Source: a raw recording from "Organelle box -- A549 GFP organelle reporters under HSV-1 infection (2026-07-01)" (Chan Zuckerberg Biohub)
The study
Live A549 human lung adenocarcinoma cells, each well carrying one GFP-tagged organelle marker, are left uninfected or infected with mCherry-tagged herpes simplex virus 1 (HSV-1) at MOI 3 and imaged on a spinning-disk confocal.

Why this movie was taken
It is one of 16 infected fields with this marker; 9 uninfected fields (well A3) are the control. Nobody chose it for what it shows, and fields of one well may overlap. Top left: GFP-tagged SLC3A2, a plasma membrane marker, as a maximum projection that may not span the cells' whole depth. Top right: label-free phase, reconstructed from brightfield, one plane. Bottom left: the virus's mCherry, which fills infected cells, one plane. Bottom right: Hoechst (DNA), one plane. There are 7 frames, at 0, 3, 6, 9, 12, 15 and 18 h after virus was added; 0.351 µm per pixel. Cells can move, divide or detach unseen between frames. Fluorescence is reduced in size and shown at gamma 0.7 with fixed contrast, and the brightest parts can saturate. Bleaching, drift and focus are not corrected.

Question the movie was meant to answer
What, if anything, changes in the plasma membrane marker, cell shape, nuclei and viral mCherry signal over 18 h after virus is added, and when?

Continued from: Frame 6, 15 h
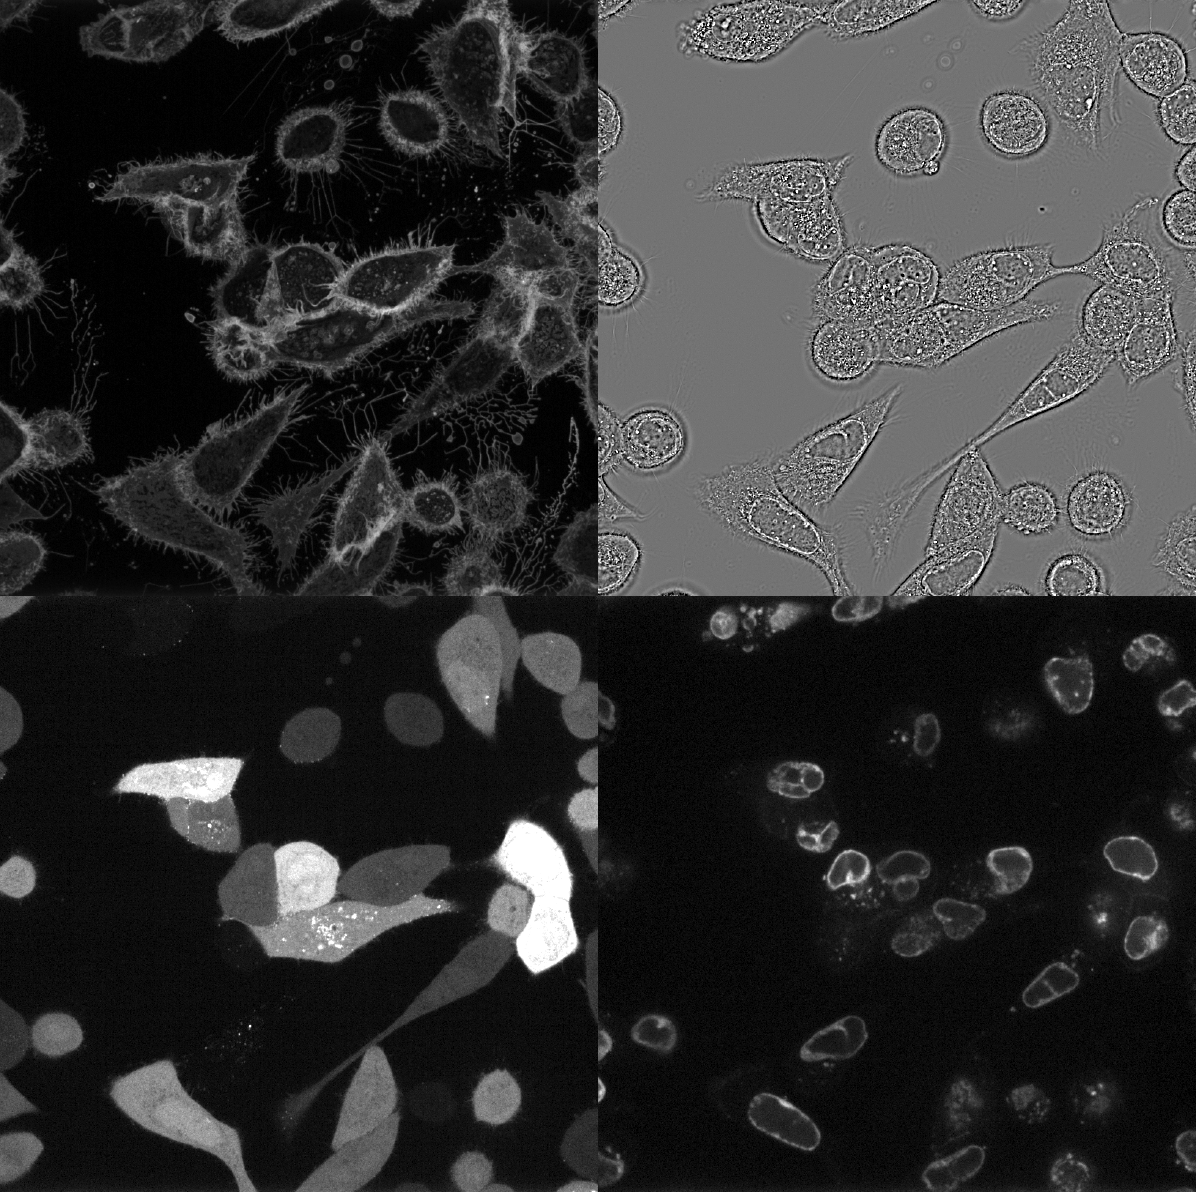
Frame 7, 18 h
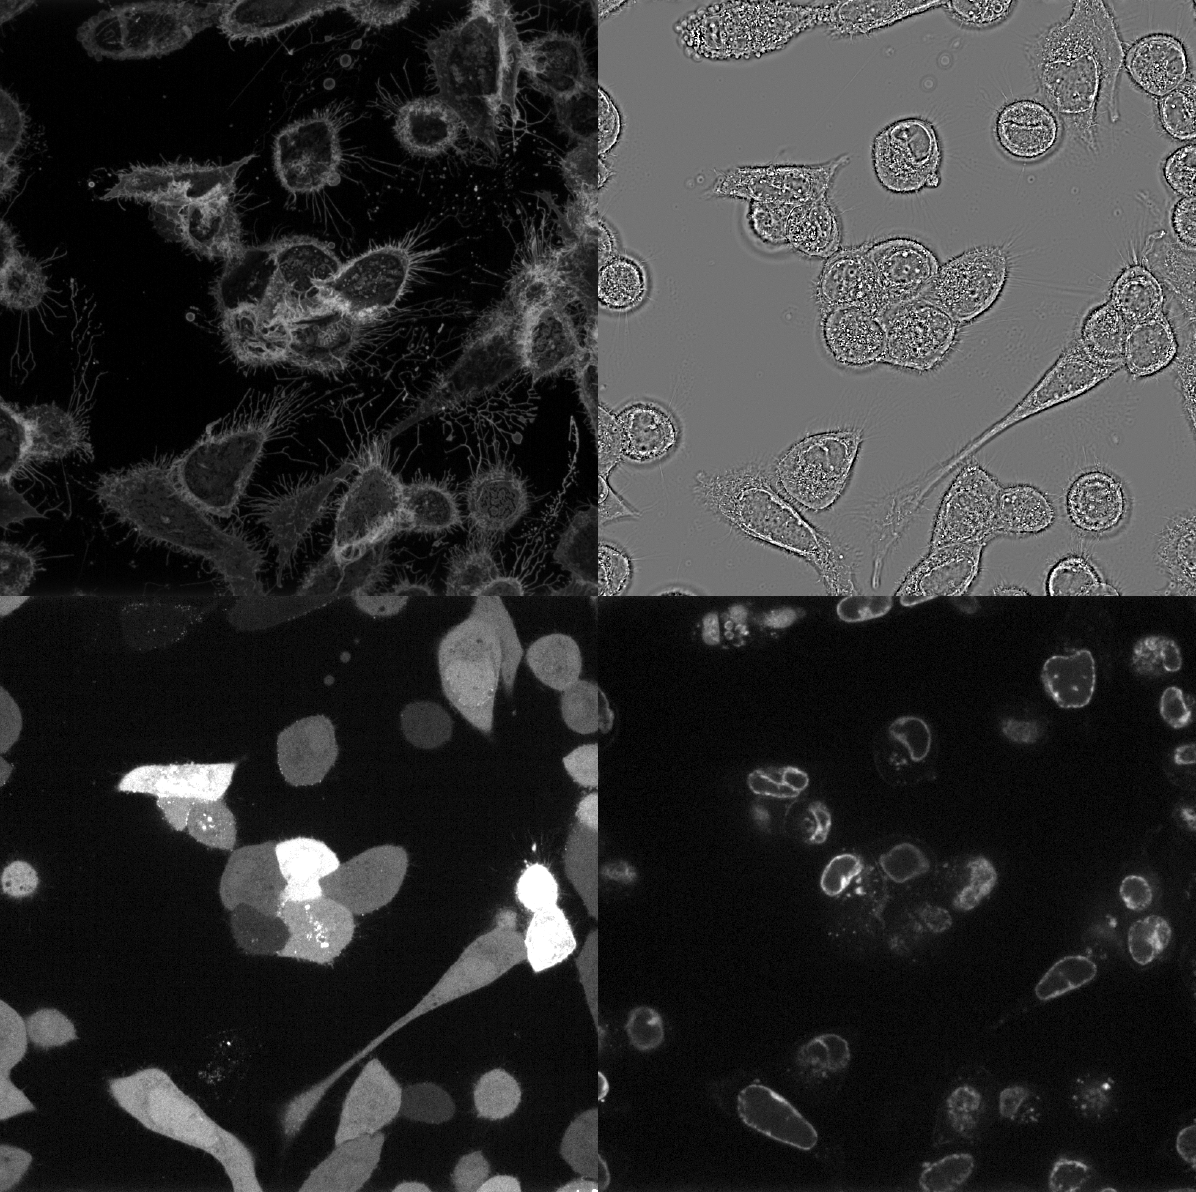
By 18 h, contraction dominates in the central cluster, while reporter levels still climb in most cells. The puncta-bearing spindle cell and its neighbour have drawn in their long ends and packed together, and one far-side cell has shrunk from its re-spread form to a sphere with mCherry-filled retraction fibres. Its re-spreading was therefore temporary. Weakening adhesions under continued actomyosin tension would probably produce this. Cells now cover about half the field, whereas uninfected fields have closed almost completely and still contain dividing cells; no mitotic figure appears here.

The cell that rounded below the cluster at 15 h, nearly without mCherry, is now clearly positive, as is the small cell that had been covered in knobs. Both support shape change before readily detectable reporter. The lower spread cell has also contracted and its nucleus has become rounder, yet it still shows only puncta, so infection with poor reporter expression or uptake of material remains possible. Its positive neighbour and the long thin cell stay extended.

Most positive cells retain diffuse mCherry, arguing against widespread lysis. A small far-side cell has largely lost its signal, but its body is intact in phase and its nucleus had already blurred at 15 h, so movement out of plane is likelier than leakage.

SLC3A2 within cells is about half its starting level, yet still coats surfaces and fibres; its stronger signal within the cluster probably reflects crowded, folded membranes. Two of the three mCherry-bearing swellings on the upper fibres have brightened again, while the third has not.

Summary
HSV-1 expresses its genes in the nucleus and, in other work, replicates there while pushing host chromatin to the nuclear edge (PMC6832731). At 0 h these A549 cells formed a largely spread island with textured nuclei and SLC3A2 over surfaces and borders. By 3 h a few cells had contracted, without detectable mCherry. At 6 h the reporter appeared in about 5 of 34 nuclei, retraction fibres were widespread and SLC3A2 had begun to dim. By 9 h mCherry covered about two-thirds of nuclei, and DNA rims surrounded dark interiors, probably where viral replication compartments displaced chromatin. From 12 to 15 h nearly all remaining cells became positive, so infection advanced as staggered single-cell programmes. Contraction probably reflects actomyosin tension outlasting adhesion, but it was reversible: two far-side cells re-spread by 9 h, and one was a sphere by 18 h. By 18 h cells covered about half the field instead of three-quarters, and most kept their mCherry, arguing against widespread lysis.

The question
Every measure changes. mCherry: none at 0 or 3 h, a few cells at 6 h, most at 9 h though often faintly, nearly all by 15 h. Shape: a few cells by 3 h, widespread by 6 to 9 h. Nuclei: deformed from about 6 h, rimmed from 9 h, with no mitotic figure after 0 h. SLC3A2: signal within cells falls by about half over 18 h, mostly between 3 and 9 h, in flat cells as well as rounded ones, without clear wholesale internalisation. Two uninfected fields from the control well stay spread, close their gaps, keep textured nuclei and dividing cells, show no mCherry and hold SLC3A2 steady. Infection is therefore the likely cause, and bleaching cannot explain the dimming. Host shutoff is a probable mechanism, and HSV-1 is known to strip some solute carriers from the surface (PMC7539533), but rounding out of the projected depth may add to it. Infected and control cells are one well each, and three-hour gaps and single-plane nuclei limit exact order.

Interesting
1. Host changes often run ahead of the reporter. The large upper cell lost SLC3A2 by 9 h with no mCherry, then collapsed by 12 h with only a trace; the small lower cell blebbed before turning positive; the long thin cell and the lower spread cell had DNA rims by 12 h with almost none. The lower spread cell then shows only puncta to 18 h, so its reporter expression may be poor or it may have taken up material. Confidence in the pattern is moderate, in the cause low. Staining for ICP4, ICP8 and lysosomes would test this.

2. Round SLC3A2-lined swellings, resembling migrasomes, appear by 9 h on fibres left near the upper cells. They hold faint mCherry from 12 h, and two of three keep brightening to 18 h. That is not expected of sealed, shed fragments unless trapped mCherry is still maturing, so some are probably still connected through fibres. Confidence in the pattern is high, in connection moderate; a role in viral spread is a guess. Photobleaching one swelling, capsid labelling and faster imaging would test it.

3. The long thin cell stays extended while gaining mCherry, as neighbours contract. Infection stage, adhesion strength or cell state could decide shape. Confidence is moderate for the difference, low for the cause. Tracking many cells with paxillin and actin markers, with and without myosin inhibition, would test it.

